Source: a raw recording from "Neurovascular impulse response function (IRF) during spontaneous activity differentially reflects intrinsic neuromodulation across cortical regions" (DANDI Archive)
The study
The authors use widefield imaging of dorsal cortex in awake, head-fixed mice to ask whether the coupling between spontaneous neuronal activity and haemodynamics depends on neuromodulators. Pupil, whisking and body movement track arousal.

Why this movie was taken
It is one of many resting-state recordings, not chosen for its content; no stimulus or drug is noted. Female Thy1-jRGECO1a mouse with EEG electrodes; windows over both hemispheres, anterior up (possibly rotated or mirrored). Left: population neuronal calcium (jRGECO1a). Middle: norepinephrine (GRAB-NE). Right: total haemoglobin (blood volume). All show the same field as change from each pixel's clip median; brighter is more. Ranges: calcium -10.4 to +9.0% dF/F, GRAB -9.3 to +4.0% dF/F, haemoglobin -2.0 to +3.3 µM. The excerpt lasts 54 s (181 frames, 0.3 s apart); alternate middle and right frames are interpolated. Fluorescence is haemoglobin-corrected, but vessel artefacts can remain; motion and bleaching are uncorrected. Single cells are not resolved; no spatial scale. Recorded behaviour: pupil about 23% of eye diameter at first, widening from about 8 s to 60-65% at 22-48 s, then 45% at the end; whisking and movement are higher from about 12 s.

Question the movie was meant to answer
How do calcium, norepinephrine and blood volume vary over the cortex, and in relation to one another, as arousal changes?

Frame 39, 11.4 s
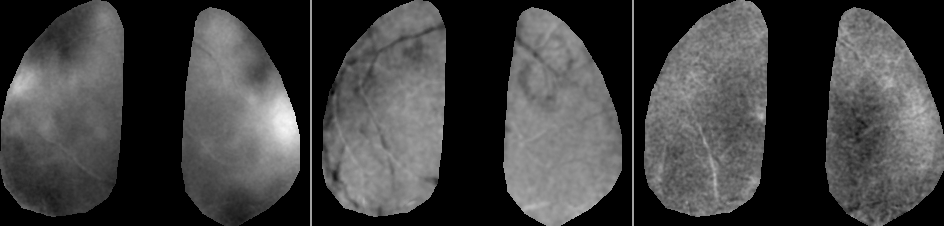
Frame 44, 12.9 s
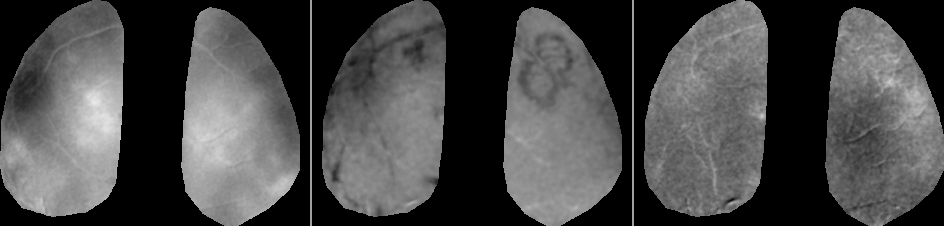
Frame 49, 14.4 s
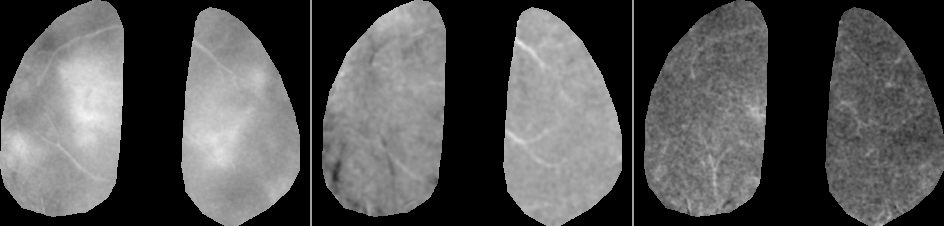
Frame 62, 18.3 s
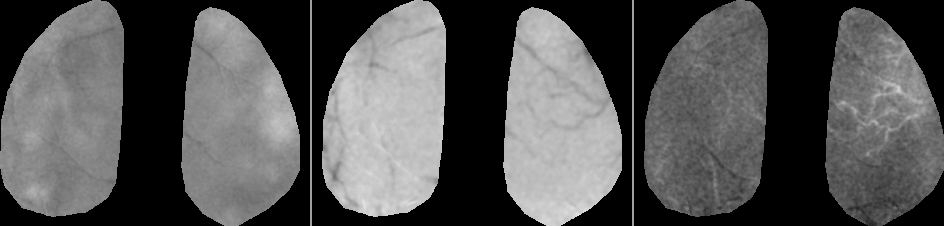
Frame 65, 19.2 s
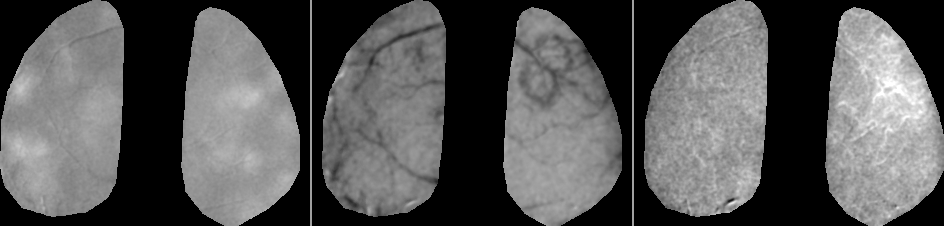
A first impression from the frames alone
Probable arteriole stays filled while tissue blood volume drops at arousal onset. Seen: between 13.8 and 14.4 s blood volume falls across the tissue of both hemispheres as GRAB-NE climbs. At 14.4-15.3 s, however, the jagged branching tree in the vessel-rich hemisphere is still brighter than the tissue around it. This is the same tree that fills at 5.1, 18.3 and 38.7 s. Inference: if it is an arteriole, the first tissue drop at arousal onset is hard to explain by noradrenergic constriction of that arteriole. Capillary or venous volume may fall first, for example through a pressure change with movement, while the supplying arteriole is relatively dilated by the medial calcium surge. Tissue haemoglobin and arteriolar tone would then dissociate for about a second, and a pixel-averaged neurovascular model would miss it. The brightness is relative to each pixel's clip median, so it shows volume above usual for that vessel, not absolute diameter.

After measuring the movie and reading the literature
Arteriole and tissue blood volume fall together
At the one arousal onset in this clip, a branching surface vessel lost as much haemoglobin as the tissue around it in the sudden drop, although over a few seconds it lost less, probably because it was already dilating modestly.

What the claim needs most cannot be run here: vessel diameters by class over many arousal onsets. There is one onset, in one mouse; none of five other movies has a comparable one. The test that could be run on the drop itself came out against it.

The first reader saw a branching pial vessel stay bright while cortical blood volume fell as the mouse woke, and proposed that the arteriole stayed full while capillaries or veins emptied.

The contrast is real. Using measured samples only, and a vessel outline from other times, the tree goes from about 0.2 uM below its flanks at 10-13 s to 0.21-0.27 above them at 13.8-15.6 s, about six standard deviations beyond shifted copies. It survives removal of in-plane motion.

The sudden drop is not a dissociation. The tree lost 1.07 uM, flanks 1.01, vein-like vessels 0.75, the left hemisphere 0.42. Tree contrast did not grow during the step. In all 12 unsaturated large drops in this clip the tree fell at least as much as tissue, mostly with no arousal onset. Elsewhere, branching vessels fell in 94 of 95 large drops, though in 18 of these less than tissue, half of them in one movie with strong motion.

A slower difference speaks for the first reader. From 10.2-13.2 s to 14.4-15.6 s the tree fell 0.31 uM and its flanks 0.72. That contrast gain lies far outside the shifted-mask null, and of six slow tissue declines in the clip this alone has the tree falling less. Within the step the tree also fell 0.15 uM less than its usual slope predicts, an unexceptional residual (8th of 87). Similar slow windows occur in four of five other movies (16 of 114), so the pattern is not confined to arousal onset.

My reading (inference, about 75%) is that a fast fluctuation shared by all compartments overlies a modest dilation of a probable arteriole that began before the drop, after calcium rose. The dilation would leave the tree less reduced without any selective emptying. Arterial identity, the cause of the shared step, and any role of norepinephrine are untested. Aliased pulse or respiration, axial motion, and the summing of vessel with underlying tissue could each shape these numbers; median subtraction hides absolute volume.

The nearest paper opened reports an early loss in draining and meningeal veins at locomotion onset, before arteries drive a rise (PMC11931294); locomotion is known to dilate pial arteries (PMC7556878). What remains new is one unreplicated event. The source paper was not reachable; its record does not separate vessel classes.

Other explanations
A. Arteriole kept up while capillary/venous volume is expelled, e.g. by movement pressure: about 15%. For: slow net fall larger in tissue and veins (-0.72, -0.58) than tree (-0.31); 1 of 1 onset. Against: in the step the tree loses as much as tissue and veins lose less (0.75). Pixels mix vessel with underlying tissue. Needs compartment-resolved diameters over many onsets; cannot be run.
B. Pure motion relief: under 5%. Motion mode jumps from -22.7 to -0.4 over frames 47-49, but contrast persists at low-motion frames and after removing it. Axial motion is untested.
C. The tree is venous: about 5%. It fills transiently, unlike the slower-changing straight vessels; vessel type is unproven.
D. Noradrenergic constriction causes the drop: cannot tell. GRAB rises about 1.4% dF/F in the same sample, but GRAB and haemoglobin steps are anticorrelated throughout (r = -0.31), which incomplete haemoglobin correction could also give.

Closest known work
PMC11931294 (opened passages), the nearest: at locomotion onset in awake mice, total haemoglobin first drops in large draining and meningeal veins, before a rise driven by pial arteries. Same: compartments separate at movement onset, with early loss outside arteries. Differs: sinus-adjacent and dural veins, trial averages, no norepinephrine.
PMC7556878 (opened passages): locomotion dilates pial arteries in awake mice, under local neural control. Differs: two-photon diameters, no tissue-volume comparison.
PMC8270975 (opened passages): onset times vary between arteriole and capillary compartments after whisker stimulation. Differs: sensory stimulus.
PMC9010417 (not opened, title and opening only): locomotion alters sensory-evoked haemodynamics.
Left as new: one unreplicated event in which flank tissue, not only large veins, loses more than the tree while norepinephrine signal rises.

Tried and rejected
- In-plane motion: mode removed, contrast persists.
- Interpolation: only odd frames used.
- Chance contrast: shifted-mask nulls. The 'A1only' variant carried a slow trend and was not used.
- Circular masks: other epochs or opposite half-clip, the latter matched to a full-clip pattern.
- Median subtraction and display clipping: the median removes absolute volume; the first 5 s filling saturates, two drops there were excluded.
- 1.67 Hz sampling could alias pulse or respiration; smoothing and widefield summation mix vessel with tissue. These could produce the shared step and its high correlation.
- The drop is not uniform: block SD 0.33 uM. By tree segment, some fell slightly more and some less than their flanks.
- Against my reading elsewhere: one half-clip has slope 0.89 (rec_16137843), with large motion.
- Vein mask comes from dark lines; vein values are provisional.

